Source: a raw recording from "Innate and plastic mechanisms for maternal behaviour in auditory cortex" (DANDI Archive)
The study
Isolated mouse pups emit ultrasonic distress calls, and virgin females co-housed with a mother and litter can learn to retrieve them. The authors imaged excitatory or inhibitory neurons of female auditory cortex during tones, recorded pup calls and calls made faster or slower, to ask how much call sensitivity is innate and how experience and oxytocin shape it.

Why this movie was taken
It is one of many recordings across animals, experience states and sound sets, not chosen for its content. Mouse EV30 (C57BL/6) is a pup-experienced, co-housed virgin; left auditory cortex was imaged in vivo by two-photon microscopy. The single grey panel shows a calcium indicator (type not recorded) in excitatory neurons; cells brighten as calcium rises with firing. Pup calls with altered intervals between syllables were played, but sound times are not stored, so no change can be matched to a call. The clip is an excerpt (raw frames 336-569 of 1220), 230 frames at about 3.9 per second, 0-58.62 s on the clip's own clock. A 5-frame (1.3 s) running mean and slight smoothing blur brief events. Contrast is fixed; motion and bleaching are uncorrected; fine flicker is photon noise. Scale unknown; orientation may be rotated or mirrored.

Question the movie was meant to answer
Do excitatory neurons change brightness while tempo-morphed pup calls are played, and if so which cells and when?

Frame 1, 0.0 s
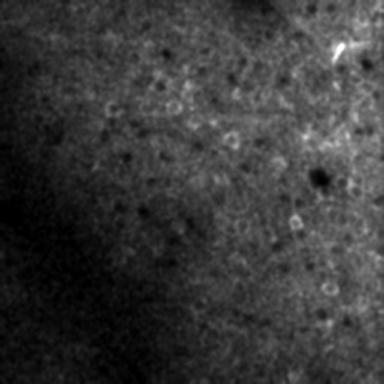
Excitatory neurons of the auditory cortex, probably layer 2/3 pyramidal cells, receive sound-driven input from thalamus and neighbouring cortex. When they spike, voltage-gated channels admit calcium, which binds the indicator and brightens it; the signal then fades as calcium is pumped out and the indicator releases it. In mouse cortex the half-decay ranges from about 0.15 s to nearly 2 s, depending on indicator and expression (PMC4177405), so here a flash summarises a burst rather than single spikes and a fast fall is not in itself suspicious. In this pup-experienced female, the experiment asks which cells respond when the gaps between call syllables are altered, and so how tightly the cortex is tuned to the natural rhythm.

At the start, a handful of somata stand out as rings, including two in the close-up, because the indicator fills cytoplasm and is kept out of the nucleus. The upper of these seems to give off a faint thin process, perhaps its apical dendrite. Between somata, the mesh of dendrites and axons gives a diffuse glow. Small dark spots are probably nuclei or unlabelled cells, and the larger dark hole is probably a blood vessel. The broad dim flank probably reflects poorer light access or expression, so silence there means little. One short, very bright structure may be a strongly labelled process. Brightness in one frame mixes expression with calcium, so these rings are not yet evidence of firing.

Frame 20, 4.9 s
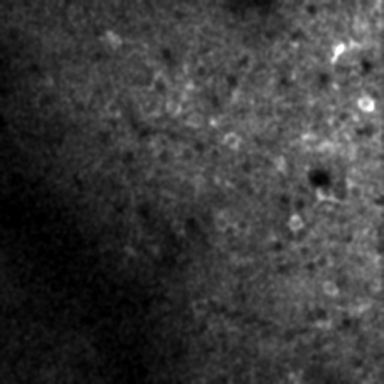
One excitatory neuron, above and to the side of the dark vessel, fires strongly. Its soma is barely distinguishable from the surrounding mesh until 3.3 s, stands out as a bright ring by 4.1 s and is still bright at 4.9 s. Other labelled somata, the very bright process and the vessel keep their place and appearance, so a local calcium rise explains this better than tissue movement. Probably a brief burst of spikes opened its calcium channels at about 4.4 s; the flat top is roughly as long as the 1.3 s averaging, so it does not show that firing was sustained.

Within about a quarter of a second of that burst, a thin forked process lights up against the vessel, probably a dendrite of a cell whose soma lies out of plane, carrying calcium from back-propagating spikes or local synaptic input. A fainter soma far across the field brightens earlier, from about 3.1-3.3 s, and stays bright for longer. Shared input could link these cells, but so could coincident spontaneous activity. The persistently bright rings mostly reflect resting indicator level, and most cells stay quiet, so the activity is sparse.

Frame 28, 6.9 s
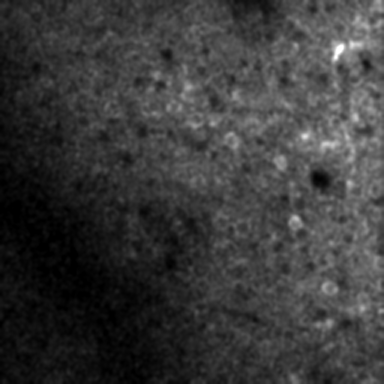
The neuron that lit up near the vessel returns to rest: its ring is still bright at 4.9 s, clearly weaker at 5.1 s and nearly lost in the surrounding mesh by 5.6 s, with no second flash. Firing has probably stopped, calcium pumps and exchangers are clearing its cytoplasm, and the indicator is releasing its calcium. Allowing for the averaging, the signal leaps within a frame or two and halves in a few tenths of a second, the sharp-rise, slower-fall shape expected of a fast calcium indicator (PMC4177405).

The forked process by the vessel and the far soma fade over almost the same interval, so a shared network drive may have ended. A shift in depth is a weaker explanation: while the three signals come and go, the very bright process, the vessel and the steady rings change no more than at quiet times, and the field as a whole looks as much like its average as usual. The fine texture that changes by 6.7 s is mostly photon noise, though a movement too small to show in it cannot be excluded.

Other ring-shaped somata persist, and no new strong response is evident.

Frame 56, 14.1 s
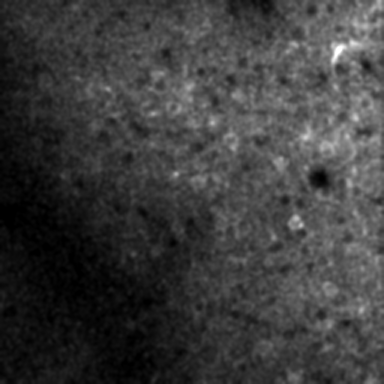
The excitatory population is nearly quiet for most of this interval: no soma brightens sharply and then decays as one would after a strong train of spikes. The far soma that was active at 3-5 s may flicker again, faintly, at about 7.5 s, close to the limit of detection. The ring-shaped somata around and below the vessel vary by only a few per cent, no more than photon noise would produce, so their slight sharpening and fading is not evidence of firing or of movement. The very bright process also holds steady.

Activity returns in small structures at the very end. From about 13.6 s a compact spot between the midway cell and the dim flank brightens, and so does a short streak farther across the field; both are still bright at 14.1 s. They are too small for whole somata and are probably stretches of dendrite or axon carrying a local calcium rise.

Quiet rings do not mean silent neurons, since one or two spikes would be hard to recognise here, but strong activity remains sparse.

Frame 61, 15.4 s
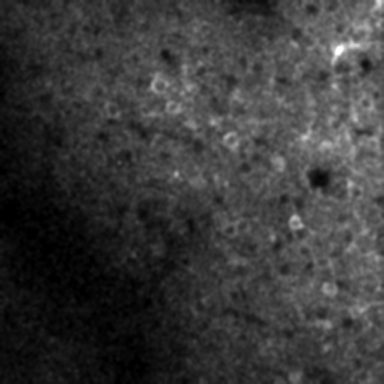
One excitatory neuron, far across the field from the vessel and up toward the very bright process's level, fires a short burst. At 14.1 s it is a dark nucleus with little more than a faint patch along one edge; its cytoplasm becomes a clear ring by 14.6 s, is strongest around 14.8-15.1 s and has faded little by 15.4 s. Its nucleus was already in view and the cytoplasm lights all the way round it, so calcium entering through spike-opened channels is the likeliest cause. Most of the rise comes in one step near 15.1 s, as expected of a brief burst that the averaging then spreads over a second.

Movement is a weaker rival. The neighbouring soma and the ring midway to the vessel change no more than noise, and the field keeps its usual likeness to its average. The compact spot between the midway cell and the dim flank stays bright until about 15.5 s, which makes it a second active element at the same time, perhaps a dendrite or axon. Without sound times, this activity could equally be evoked or spontaneous.

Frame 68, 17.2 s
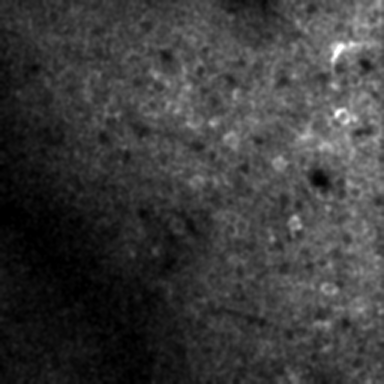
One excitatory neuron between the very bright process and the vessel fires a burst. It is indistinct at 15.9 s, appears as a ring around a dark nucleus at 16.4 s and keeps brightening to 17.2 s, with no decay yet. The climb comes in more than one step, so calcium is probably building up through several groups of spikes faster than it is cleared. The very bright process and the steady rings change little meanwhile, which favours calcium over a change of depth. This is not the neuron that lit up near 4 s: it sits about two soma widths away, nearer the bright process's column.

The far neuron that lit up near 15 s is still clear at 15.6 s, weak by 15.9 s and lost by 16.4 s. That fall of a few tenths of a second, after allowing for averaging, fits calcium clearance when firing stops. The handover from one neuron to the other shows the activity is not a single population event. Without sound times, the new response cannot be assigned to a call.

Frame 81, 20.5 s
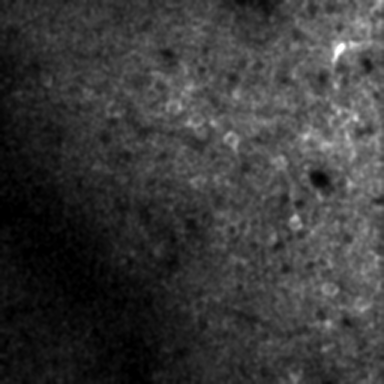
The neuron between the very bright process and the vessel loses its signal, then fires again more weakly. Its calcium peaks near 17.7 s; its soma stays bright through 18.2 s and is much dimmer by 18.9 s. The signal halves in roughly half a second, as expected when firing stops and pumps and exchangers clear the cytoplasm. At about 19.7-20.2 s the same ring brightens a second time, to well under half the first peak, and by 20.5 s it is fading again. A repeat about two seconds later in the same cell could reflect a second sound, a late rebound or spontaneous firing; the movie cannot choose.

Near the top of the field, a thin process brightens at about 17.4-18.7 s, close to the time of the first burst. It is probably a dendrite or axon that is active too, though nothing links it to this cell. The midway soma and the very bright process change no more than noise, so movement is not needed to explain the fall. No other soma clearly bursts.

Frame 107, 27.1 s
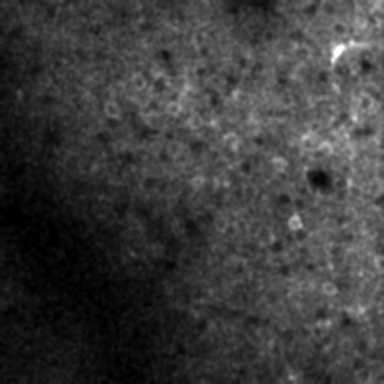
One excitatory neuron in the lower field fires a brief burst while the rest of the population stays quiet. This soma, toward the dim flank from the lower ring, is absent at 23.8 s, rises from about 24.3 s, stands out as a partial ring at 24.8-25.1 s and is gone by 26.1 s. Its brightness increases by about 60 per cent as displayed and then halves within a few tenths of a second, which fits calcium entering during a few spikes and being cleared. The incomplete ring probably means the plane cuts the soma unevenly, or that dendrites leave on one side.

The other changes are too small to interpret. The far ring-shaped soma, the large ring, the midway cell and the soma beside the vessel all waver within what photon noise produces, and they do not waver together as a shift in depth would require. The neuron that fired at 17-20 s stays at rest, so its activity came in bursts and was not sustained. At this level of activity, a few cells per minute, most neurons could be ignoring the calls or responding too weakly to show.

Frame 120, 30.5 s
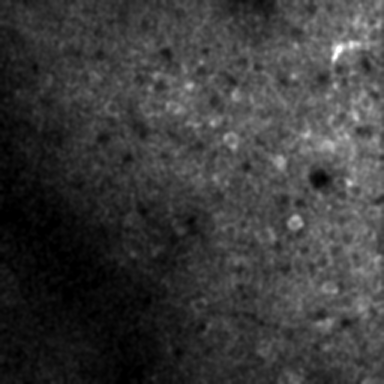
One excitatory neuron far across the field fires a burst at the start of this interval. A small ring appears on the dim-flank side of the far dark nucleus, is already visible at 27.1 s, strengthens to about 27.9 s and is lost by about 28.6 s. Its brightness rises by roughly 80 per cent while its neighbours hold steady, so calcium entering during a few spikes and then being cleared fits well. It lies beside the neuron that fired near 15 s but is a separate cell, so close neighbours are active at different times.

The soma beside the vessel may also become slightly more active: it looks fuller and brighter at 29.4-29.9 s and shrinks somewhat by 30.5 s. The gain is only about 15 per cent, little more than noise, so a few spikes are possible but not shown. Thin lines seem to reach from it on both sides, perhaps its dendrites, but they too are barely above noise. The midway soma, the soma just above the vessel and the very bright process do not change measurably. Strong firing therefore stays confined to single cells.

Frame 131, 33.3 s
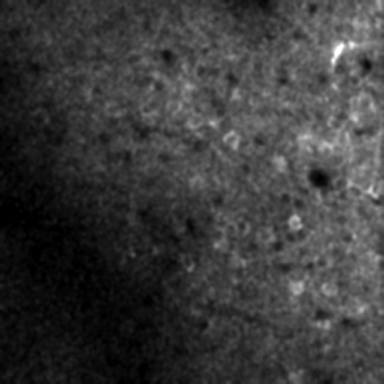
Three excitatory neurons brighten in turn, probably through separate short bursts of firing. The soma next to the ring well below the vessel, toward the dim flank, is faint at 30.5 s, strengthens from about 30.7 s, stays bright through 31.5-32.3 s with a hint of two peaks, then fades almost into the mesh by 33.3 s. A second soma, between that cell's level and the soma beside the vessel's but farther toward the dim flank, is bright around 31.7-32.8 s, strongest near 32.3 s, and nearly gone by 33.3 s. A third, lower still, is absent at 32.3 s but bright at 32.8-33.3 s, while its ring-shaped neighbour stays nearly steady.

The staggered timing argues against one shared volley reaching all three at once, and a jump in depth would not expose them one after another while the steady rings and the vessel keep their appearance. Sequential firing in a local group, driven by successive sounds or by spread through recurrent connections, is more likely. By 33.3 s a forked process, probably a dendrite, brightens beyond the vessel and a small body toward the dim flank begins to glow, so activity is spreading rather than subsiding. None of these responses can be tied to a call.

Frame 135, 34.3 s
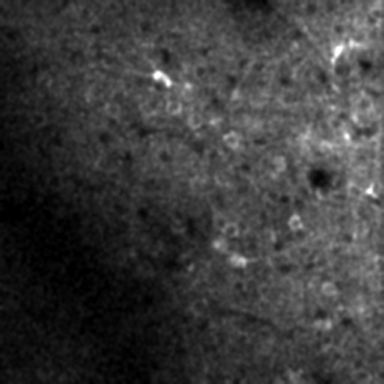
Excitatory activity reaches its strongest point so far, with several neurons and dendrites lighting within about a second. Far across the field beyond the midway cell, a crescent appears at 33.5 s, intensifies quickly to 34.0 s and stays bright at 34.3 s, with thin lines fanning from it, probably dendrites carrying calcium let in by back-propagating spikes. The crescent hugs the dark nucleus of the neuron that fired near 15 s but lies just outside that cell's ring, whose far side stays near its resting level. It is probably part of a neighbouring cell pressed against it, or a thick process, rather than the same soma.

Beyond the vessel, the forked process peaks at 33.8-34.0 s. In the lower field toward the dim flank, a small body that began to glow near 33.0 s and a larger soma beside it both brighten, the soma extending a long thin process. A compact spot just above the vessel lights by 34.3 s.

The lower cell that was bright at 33.3 s is almost lost by 34.0 s; after allowing for averaging, that is within the range of a fast indicator. So many near-coincident rises suggest shared drive, from a sound, arousal or recurrent excitation, and the steady rings show no matching change of depth.

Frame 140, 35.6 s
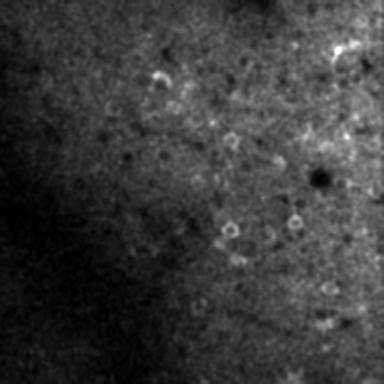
The crescent's cell is clearing its calcium after a burst: the arc stays bright through 34.6 s, then dims stepwise to a thinner arc by 35.6 s, and its fanning dendrites fade too. The half-decay of about half a second fits real firing.

A second neuron, level with the ring well below the vessel and toward the dim flank, bursts next. Its faint outline at 34.3 s becomes a clear ring by 34.6 s, is brightest around 34.8-35.3 s and has dimmed slightly by 35.6 s. The lower soma with the thin process flares again at about 34.8 s before fading, and the small body between them stays bright until nearly the end. These three somata form a tight cluster, so local recurrent connections could be passing excitation among them, though shared input with different delays would look the same. The compact spot just above the vessel is also brightest at about 34.8-35.3 s, probably a dendrite or axon seen end-on.

The forked process beyond the vessel is nearly lost within half a second, which is quick but consistent with clearance from a thin process, where calcium falls readily. The soma beside the vessel and the ring below it vary only as much as noise. None of these bursts can be tied to a call.

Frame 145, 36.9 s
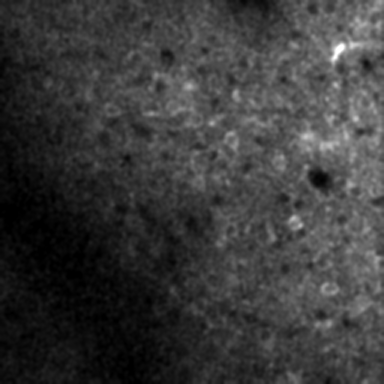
The excitatory neurons that lit up around 34-35 s return to baseline. The crescent dims to a faint rim by 36.3 s, and the ring-shaped cell toward the dim flank drops from clear at 35.6 s to a barely visible outline by 36.3 s, along with the small body and soma just below it. Spiking has probably stopped and calcium is being cleared. They reach rest together although they started at different times because the crescent's cell, which lit first, also fades more slowly; no common loss of focus is needed.

Activity does not end quite everywhere. The forked process beyond the vessel brightens a second time, more weakly, at about 36.1 s, so its cell probably fires again just after the main cluster. A small structure on the far side of the midway soma also brightens at about 36.1-36.9 s, perhaps a stretch of dendrite or a soma grazed by the plane.

The ring well below the vessel and the soma beside the vessel look slightly different from frame to frame, but within the limits of photon noise. No soma clearly starts a strong new burst, so the population has moved from its busiest few seconds back to its usual sparse state.

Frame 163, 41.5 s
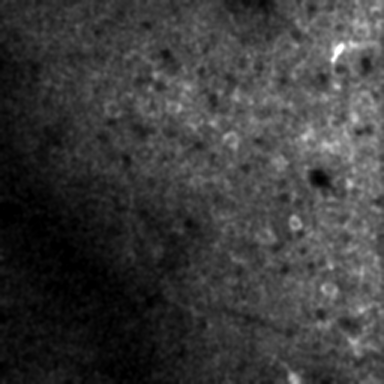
Excitatory cells are quiet for most of this interval, then three in the lower field light up together at its end. A soma at the lower edge, faint until about 41.0 s, is bright by 41.5 s with a thin process, probably a dendrite. Beyond the lower ring, a branched structure, probably a neuron's soma or dendritic branch point, is indistinct at 40.7 s and clear by 41.5 s. Both start within about half a second of each other and roughly double once averaging is allowed for, so near-synchronous bursts from shared input could be letting calcium into both. If so, they should decay soon.

The third is a weaker rise in the soma beside the ring well below the vessel, which returns as a broad, faint outline from about 41.0 s. It is the cell that fired at 31-33 s, not the ring-shaped neuron farther toward the dim flank that fired near 35 s, and this is its second event about ten seconds later.

The lower ring and the dark streak, probably a capillary, waver only as much as photon noise allows, and the whole field keeps its usual appearance, so a shift in depth is less likely than coordinated firing.

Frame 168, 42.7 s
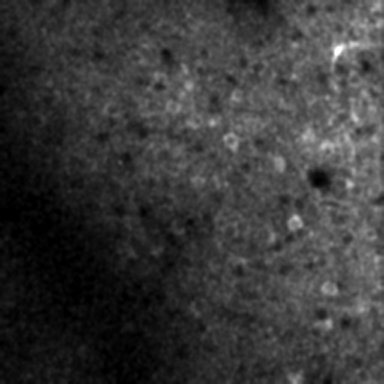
The lower-field cells that lit up together finish their bursts and clear their calcium. The branched structure is clear at 41.7 s, faint by 42.0 s and gone by 42.2 s. Averaging hides its true course, which is an abrupt rise followed by a fall that halves in about a third of a second, well within the range of fast calcium indicators (PMC4177405). The soma at the lower edge, which started slightly later, holds until 42.0 s, then dims to a weak patch and loses its thin process by 42.7 s. Similar decays after nearly common onsets fit a shared input that stopped.

The broad outline of the soma beside the ring well below the vessel shrinks to a thin sliver over the same period, so its weaker event ends with theirs. Passage through the focal plane is less likely, because the dark streak, probably a capillary, keeps its contrast within noise and the steady rings do not change together. The lower ring and the soma beside the vessel look slightly altered, but no more than photon noise would make them. No soma clearly starts a new burst.

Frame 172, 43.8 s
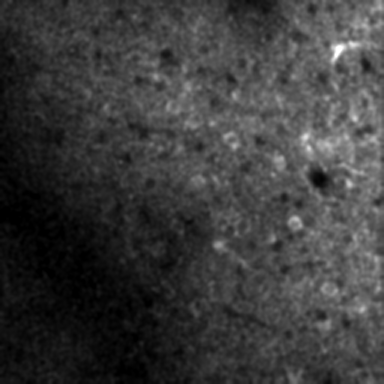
A small excitatory cell body toward the dim flank from the ring below the vessel fires a burst. It is at baseline at 42.7 s, emerges at 43.3 s and strengthens to 43.8 s, and a thin process, probably its dendrite, brightens with it. It is the same body that glowed for about three seconds at 33-36 s, and the larger soma beside it, active then, stays dark now. That independence argues against a return of the same depth, which should have shown both, and makes this a repeat response of one cell.

Other elements join in at nearly the same moment. Above the vessel, a bright spot sharpens from about 43.5 s, and a thin process appears beside the vessel; both are probably dendrites or axons. Several small structures rising together suggest a shared drive, such as a sound or a change of brain state, though coincidence is possible.

The probable capillary in the lower field and the lower ring vary only within noise, so they give no sign that the tissue moved. If firing is brief, these signals should now decay.

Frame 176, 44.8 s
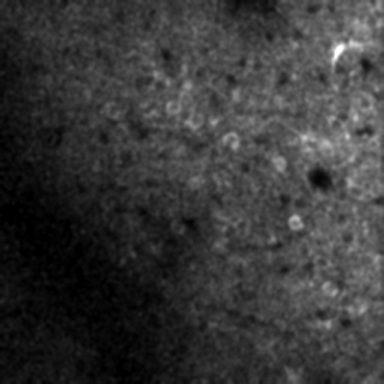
The small cell toward the dim flank finishes its burst and clears its calcium. Its thin process, probably a dendrite, is nearly lost by 44.3 s while its body is still bright, and the body fades almost into the mesh by 44.8 s. Earlier loss from the process is what clearance predicts, since a thin dendrite has more membrane for its volume and empties faster than a soma, though its weaker signal would also drop below noise sooner. The decay is quick, halving in a few tenths of a second once averaging is allowed for.

The process beside the vessel and the bright spot above it fade over the same interval, so the elements that rose together also fall together, consistent with one brief shared input that ended.

The faint ring-shaped somata of the upper field do not brighten measurably, and the dark lines that seem to come and go in the lower field are no stronger than those noise draws elsewhere, so neither a population response nor a change of depth is established. The ring below the vessel stays nearly steady.

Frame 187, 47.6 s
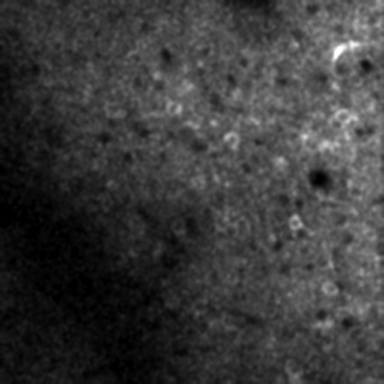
The excitatory neuron between the very bright process and the vessel begins a new burst. Its dark nucleus with a faint rim is already traceable from about 45.3 s; the rim strengthens from 46.6 s, brightens at 47.1 s and is a clear ring by 47.6 s, with no decay yet. Because the nucleus is in view while the cytoplasm brightens, calcium entering during spikes is the likeliest cause. The ring sits at the same place and has the same shape as the one at 17-20 s, so this is the same neuron responding again, now to about half the earlier peak. It is a different cell from the one that lit up near 4 s.

A neuron driven by a recurring sound would fire like this, but so would one that bursts spontaneously a few times a minute. The soma beside the vessel, the ring below it and the thin lines around them vary only within photon noise, so they do not show a change of focus. The upper-field rings stay at rest, giving no support for a shared response: this neuron is probably acting alone among the cells in view.

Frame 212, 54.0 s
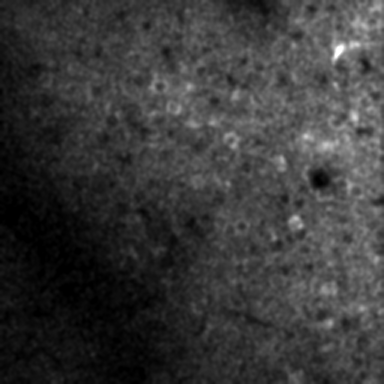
The neuron between the very bright process and the vessel stops firing and clears its calcium more slowly than other cells have. Its ring at 47.6 s is already weaker at 48.6 s, faint by 49.7 s and lost in the mesh by 50.7 s. The fall has a shoulder near 49.5 s, so a weaker second burst probably slowed it. By 54.0 s what looks like its dark nucleus is traceable again with only a dim rim, as expected of a resting soma still in view.

Two long thin processes in the upper field light up together, the clearer near the top edge from about 48.6 s and another lower down from about 49.1 s, and both are gone by about 50.7 s. They are probably dendrites or axons carrying a calcium signal of their own, perhaps from cells outside the plane, since they appear and vanish in step while the steady landmarks hold. Whether they belong to one cell cannot be seen.

A small bright spot beside the faded ring persists, so it is probably labelled structure rather than a burst. By 54.0 s a far soma shows a clearer rim around its nucleus, perhaps the start of a new rise. There is no evidence of firing shared across the population.

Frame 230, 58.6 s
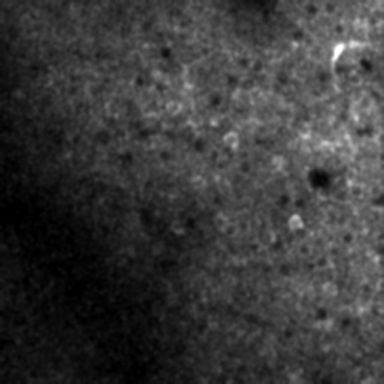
One excitatory neuron, the far soma whose rim was already clear at 54.0 s, fires a weak burst and then a strong one. A first, smaller rise comes at about 54.3-54.5 s; the ring is modest at 54.8 s, slightly weaker at 55.5 s, then vivid at 56.3 s and 57.1 s around a nucleus that was in view beforehand. The ring just below it and the midway soma change little, so calcium entering this one cell through spike-opened channels fits better than a depth shift. Its brightness more than doubles, among the largest rises in the movie.

The fall fits clearance. The signal halves in about half a second, the ring is faint by 57.9 s and the cell is nearly lost by 58.6 s. At rest this soma is barely brighter than its surroundings, so its nucleus stands out poorly once the cytoplasm has emptied, and loss of focus is not needed. The very bright process stays as it was.

The ring is centred on the same nucleus as the one that lit near 15 s, so this is a repeat response of the same neuron, now stronger. The population ends as it began, with sparse activity and no response attributable to a call.

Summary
Excitatory neurons of the auditory cortex turn synaptic input into spikes. Spikes open calcium channels, and the entering calcium brightens the indicator until it is pumped out. In this pup-experienced female, strong activity is sparse: most somata stay near baseline, while roughly fifteen cells or cell fragments each brighten briefly, at different times. Sparse firing is also the rule in awake rat auditory cortex, where sounds strongly drive fewer than 5% of neurons at any instant (PMC2214813). Allowing for the 1.3 s averaging, the better-resolved flashes mostly jump within half a second and then halve in about 0.2-0.5 s, in the range of calcium indicators in mouse cortex (PMC4177405).

Two neurons clearly repeat: the one between the very bright process and the vessel (17-18, 20 and 47-49 s) and a far soma (15, 54 and 56-57 s). Activity is densest at 31-36 s. The tissue is steady for this minute: sideways movement is under one pixel, and the flicker of rings, thin lines and the probable capillary is what photon noise predicts. A real movement in a companion recording of the same field lasted about six seconds and altered the very bright process and much of the texture; nothing like it occurs here. Movements too small to rise above noise remain possible.

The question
Partly. Some excitatory neurons do change brightness, and the main changes are probably firing, but the movie cannot show that altered-tempo calls caused it. Sound times are missing, and one minute offers no quiet control or known repeats. Of the frames above, 4.9 s shows one neuron beside the vessel; 17.2 s and 47.6 s show the same neuron twice; 15.4 s and 56.8 s show the far soma twice. The 34.3 and 35.1 s frames show the cluster: a crescent beside that far soma, a forked process, and three neighbouring somata toward the dim flank. Weak responses could be hidden by noise and averaging, so quiet cells are not proven unresponsive.

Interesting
1. Several cells respond more than once: the two above, a soma beside the ring well below the vessel (31-33 and 41.5 s), and a small body toward the dim flank (33-36 and 44 s). Recurring sounds would do this, as would spontaneous bursting. Confidence in the repeats is high for the first two and moderate for the others; their cause is unknown. The sound log and more trials would test it.

2. Eight sites begin to brighten within about two seconds at 33-35 s, and smaller groups rise nearly together at 4.4, 41 and 44 s. A sound, arousal or recurrent excitation could recruit them. Confidence in near-coincidence is good; in shared cause, low. Sound times with pupil and body tracking would separate these, and a calcium-insensitive second label would check for small movements.

3. The midway soma and the ring below the vessel remain bright without a convincing burst. They may express more indicator, or hold raised calcium through steady firing. Their persistence is clear; its cause is not. A calcium-insensitive reference label and targeted electrical recording would distinguish these.

